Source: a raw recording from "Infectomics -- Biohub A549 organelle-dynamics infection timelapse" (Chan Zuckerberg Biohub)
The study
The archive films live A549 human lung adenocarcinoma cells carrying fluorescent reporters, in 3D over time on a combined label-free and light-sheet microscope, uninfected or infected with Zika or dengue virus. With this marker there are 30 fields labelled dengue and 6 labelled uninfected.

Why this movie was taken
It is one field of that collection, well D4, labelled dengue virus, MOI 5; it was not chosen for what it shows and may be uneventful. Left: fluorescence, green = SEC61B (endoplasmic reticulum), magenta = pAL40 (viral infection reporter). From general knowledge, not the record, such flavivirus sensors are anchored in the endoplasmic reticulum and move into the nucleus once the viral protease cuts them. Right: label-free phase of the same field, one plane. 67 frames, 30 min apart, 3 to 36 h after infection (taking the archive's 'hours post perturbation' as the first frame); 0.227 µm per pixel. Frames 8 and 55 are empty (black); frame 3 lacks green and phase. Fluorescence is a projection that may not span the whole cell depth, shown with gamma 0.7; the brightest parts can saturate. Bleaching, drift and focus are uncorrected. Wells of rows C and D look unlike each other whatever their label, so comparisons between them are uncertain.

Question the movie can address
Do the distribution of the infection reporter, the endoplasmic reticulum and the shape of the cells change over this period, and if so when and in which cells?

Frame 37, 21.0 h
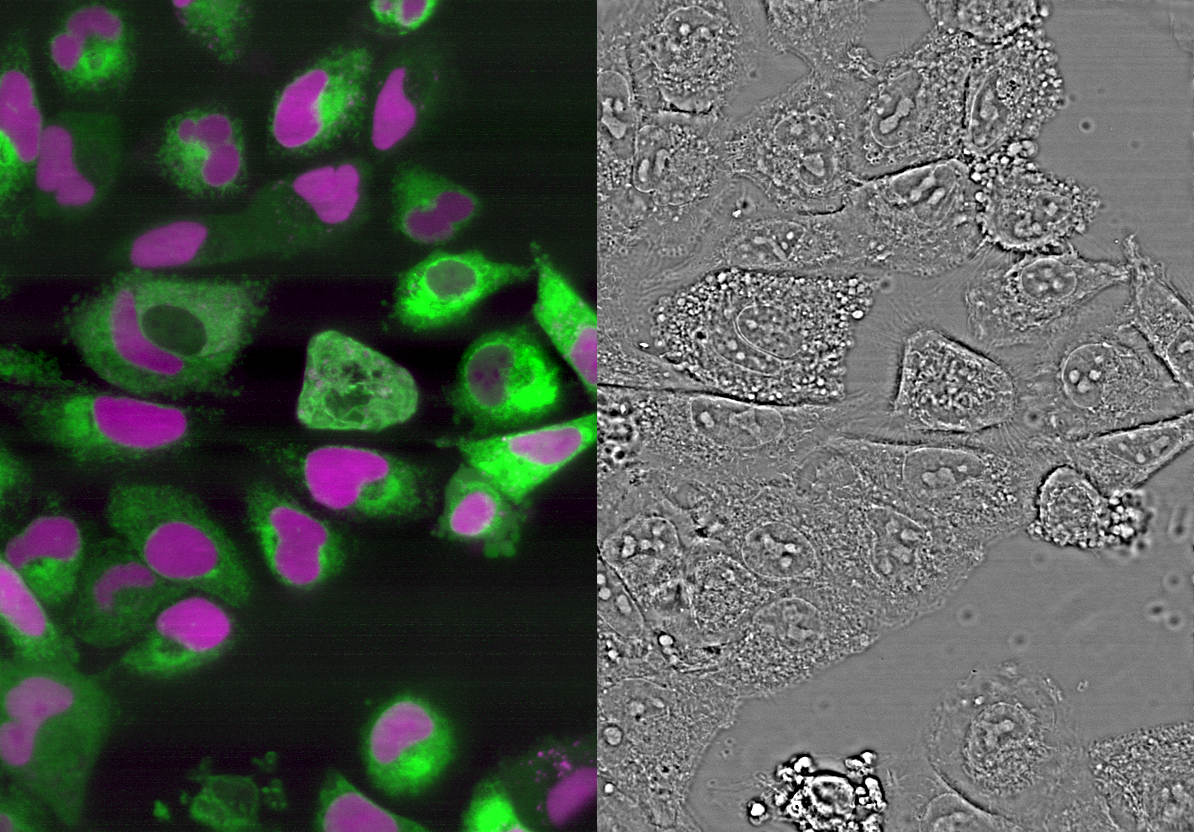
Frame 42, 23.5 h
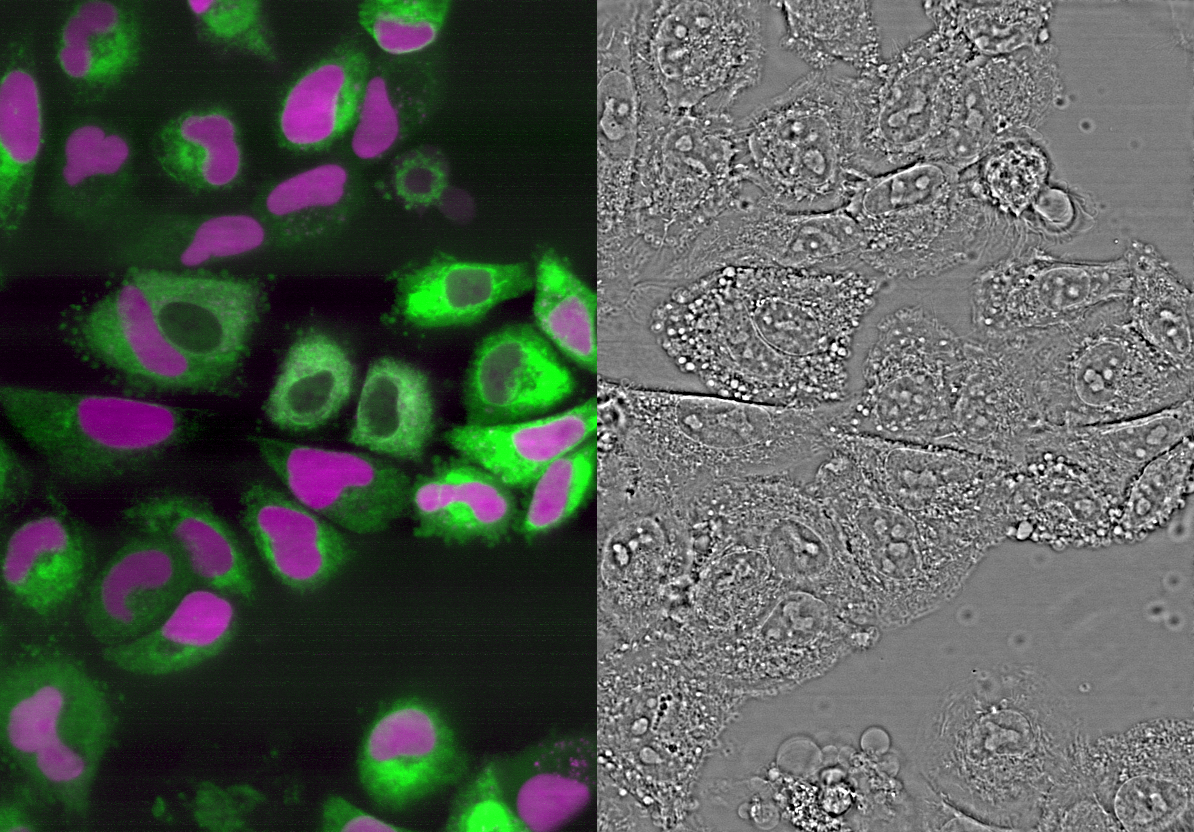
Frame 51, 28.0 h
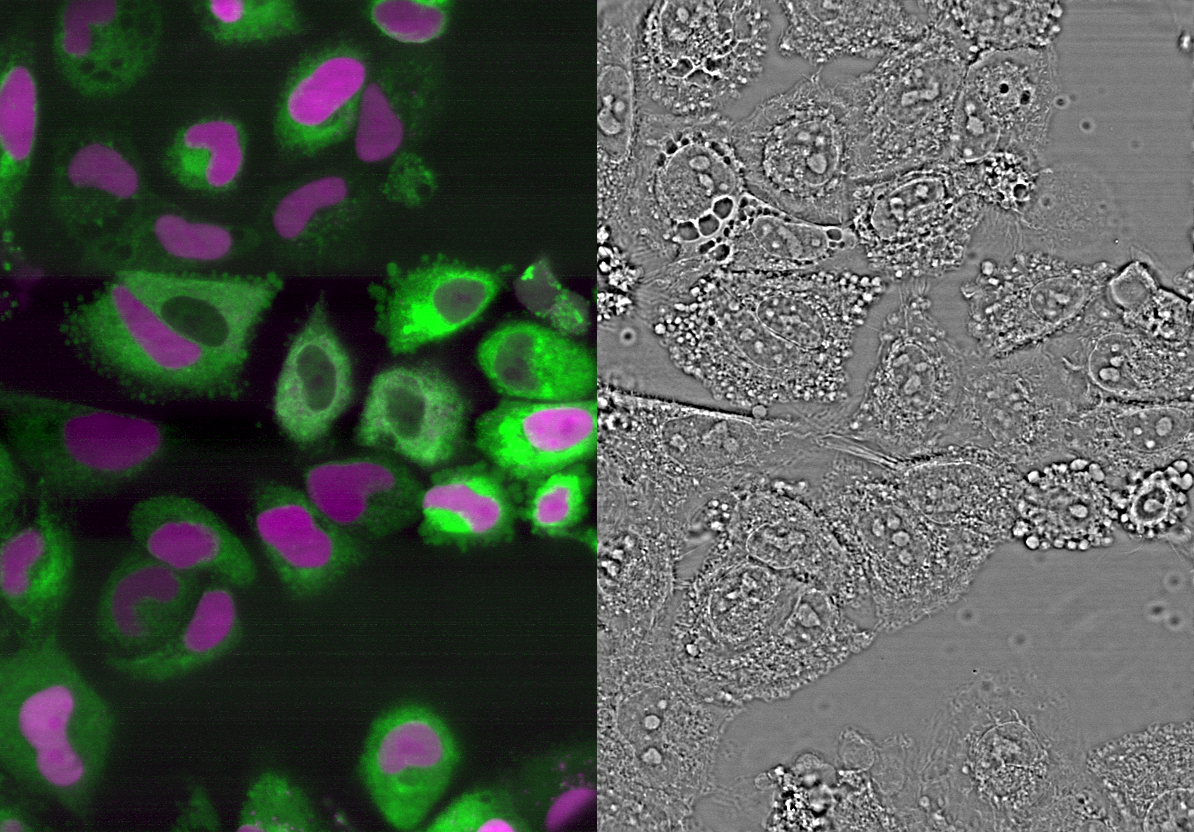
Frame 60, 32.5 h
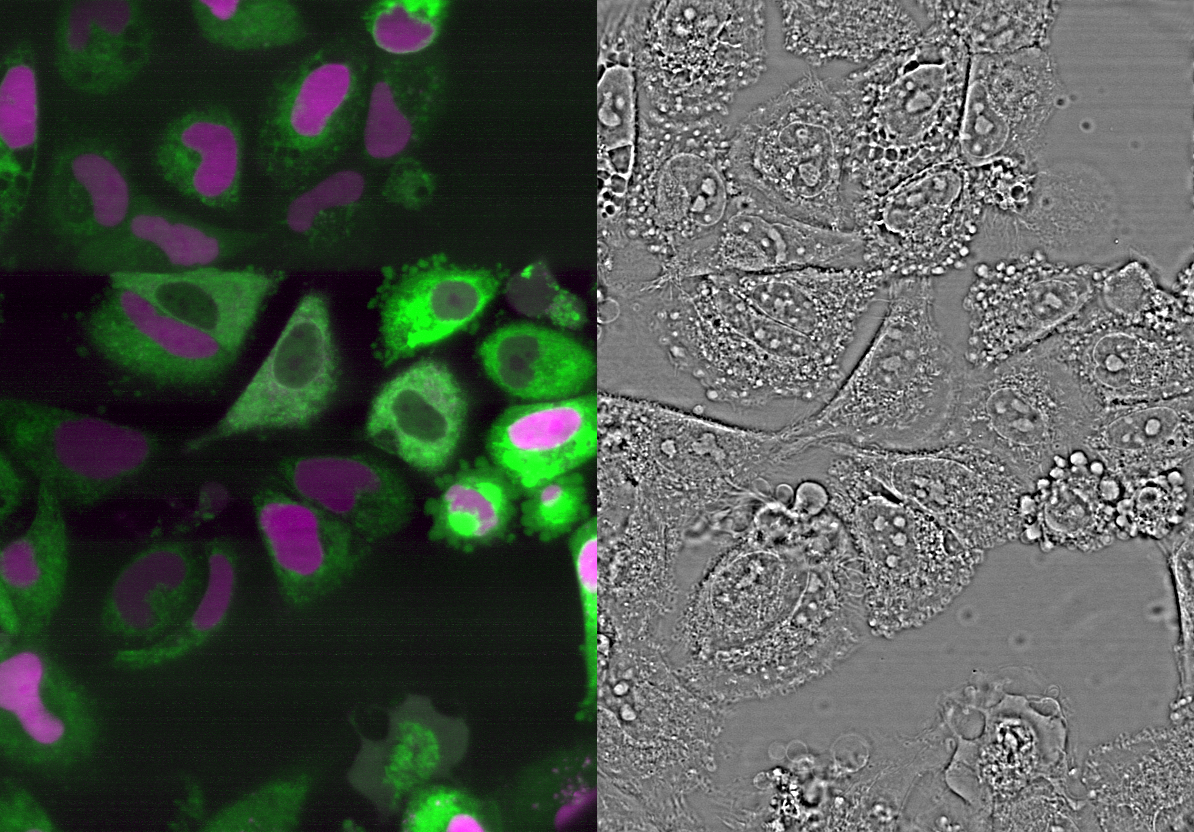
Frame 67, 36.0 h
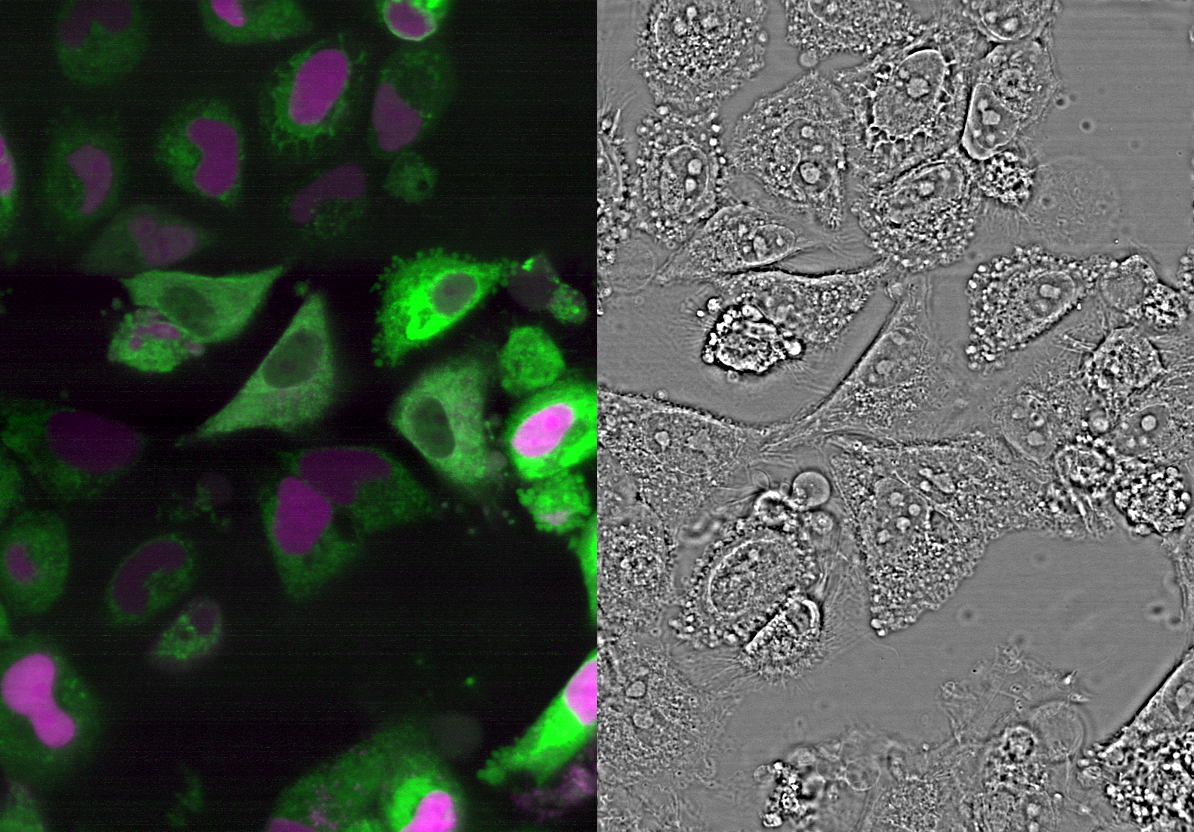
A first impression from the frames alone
Nuclear reporter drains into the cytoplasm and returns without division. Seen: three interphase responders lose much of their nuclear reporter to a brightened cytoplasm and refill within about an hour; a fourth is still leaking when the movie ends and its nucleus is creased. All fall in the last 5 h, and the nuclear-dark daughters cannot report such an event. Inference: envelope rupture and repair is likely, and a temporary import defect is the main rival. If rupture, nuclear DNA would be exposed to cytosolic sensors in cells that survive.

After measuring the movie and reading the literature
Infected cells' nuclei leak, then refill
Late in two dengue-labelled movies, four cells that did not divide spilled a nuclear fluorescent protein into the cytoplasm and pulled it back within about an hour, which looks most like the nuclear envelope tearing and resealing, although no direct test of tearing was possible.

No test that would prove a torn nuclear envelope could be run: the movie has no rupture marker, no chromatin marker and no z-stack, and the uninfected wells hold no nuclear reporter. What is seen is nuclear reporter leaking out and returning.

Cells that respond to dengue carry the cleaved reporter in the nucleus, a crude test of whether the nucleus is sealed. In the last five hours it fails and recovers in three of the four named cells. The kidney-shaped nucleus falls from a nuclear-to-cytoplasmic ratio of 17 at 30.5 h to 2.1 at 31.5 h and is 15.7 half an hour later. The oval one goes 16.5, 2.8, 15.7 between 34 and 36 h, and the bilobed one 18.6, 2.9, 18.1. The cytoplasm brightens while the ER and neighbours do not, so the projection alone cannot explain it. It does distort amounts: cell totals are not conserved, and the bilobed cell appears to lose and regain a third. Kidney and oval cells keep nucleoli and do not divide. The fourth cell dims without refilling or a clear cytoplasmic gain and may be dying.

One of five other movies repeats it: a D3 cell leaks at frames 62-63, refills at 64 and leaks again at 67. The other four, including the uninfected one, have almost no nuclear reporter in the frames viewed and are silent, not negative.

Rupture and resealing is the best explanation for these four refilling cells, at about 70%. The loss is abrupt, confined to single cells and in one of four recurs, with creases, a pinched neck or nuclear shrinkage. Against this, nuclei also crease or lobe without leaking. A temporary import defect remains possible, helped by reported effects of dengue protease on pore proteins (abstract only).

The trigger is unknown: vacuoles crowd two of the nuclei and one cell contracts. Other cells leak and never refill, so these may be stressed cells that sometimes recover. Lateness is suggestive but post hoc (p about 0.013 with the weak fourth cell, 0.04 without). Infection as cause and exposure of DNA to sensors are untested.

No paper accompanies the record. The nearest paper opened describes the same leak and recovery in lamin-deficient cells without virus. A dengue reporter study reports, in the passages read, only rising nuclear signal over 20 h. What remains new is the setting, which the limited search did not find in print.

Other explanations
(a) Transient import failure or raised pore permeability with an intact envelope (about 22%). For: full reversibility, and N/C never reaches 1 in the sampled frames; dengue protease is reported to alter nucleoporins (PMC7354628 abstract). Against: abrupt, one cell at a time, recurrence in 1 of 4, coupled shape change. Not excluded: cell shrinkage or osmotic stress could produce both.
(b) Focus change or incomplete projection (about 3% as sole cause). It could produce part of the nuclear dimming and probably explains the non-conserved sums. It would not brighten the cytoplasm 2.5-3.5-fold while ER signal and neighbours do not brighten.
(c) Mitosis or aborted mitosis (about 2%). Against: outline and nucleoli persist in the kidney and oval cells, no daughters. Less secure for the bilobed cell, which contracts at frame 66.
(d) Early cell death (about 3% for the refilling cells; a real possibility for the fourth). Other cells leak and do not refill: D3 lower cell frames 58-62, main-movie cell near (426,744) from frame 54, crescent cell frames 66-67.
(e) New or ER-bound reporter. Against: the signal is diffuse, disappears again as the nucleus refills, and SEC61B does not rise with it.

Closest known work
Nearest opened: PMC4962089 (passages): spontaneous transient nuclear ruptures seen with mCherry-NLS in lamin A/C-deficient MEF and HT-1080 cells. Same: sudden fall, recovery over about 10-70 min, repeats, nuclear contraction. Differs: no virus; H2B used to separate rupture from focus loss. Left as new: the same behaviour in dengue-exposed A549 cells holding a cleaved protease reporter.
PMC9640912 (opened at passages): FlavER, an ER-anchored dengue protease reporter with an NLS, time-lapsed every 20 min for 20 h in U2OS. Same: cleaved reporter enters nuclei from about 8 h. Differs: passages read report steadily rising translocation, no transient loss; filming ends at about 24 h, before the events here.
PMC7354628 (not opened; abstract only): dengue and Zika NS3 protease alter nucleoporins; bears on the import rival.
PMC8657813 (not opened; abstract only): interphase ruptures from cytoskeletal compression and ESCRT/BROX repair; no virus.
PMC8725468 (not opened; abstract only): TGFbeta1 deforms nuclei and the envelope ruptures and reforms; no virus.

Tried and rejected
Rejected as the whole explanation: focus, bleaching and global intensity steps. A field-wide drop occurs at frame 61 (mean 32.3 to 27.2), but no reversible leak begins there in the main movie and neighbours stay put. The N/C-dip detector over main and D3 recovered the cases; its other main-movie hits include divisions (frames 5, 32) and cells that do not recover (frames 40, 54). The frame 7 edge hit and some D3 hits were not individually reviewed, and it missed several divisions, so counts are not rates. Cell-wide conservation sums did not balance; masks took in neighbours or met the frame edge. Nuclear areas use a half-maximum edge and may depend on contrast. The first D3 crop missed the cell and was repeated. The crescent cell at frames 66-67 was not counted, as it is retracting with no recovery seen. A vacuole or contraction trigger for all cells was dropped because it fits only 2 and 1 of them. All 40 tool calls were used, so no further test could be run.

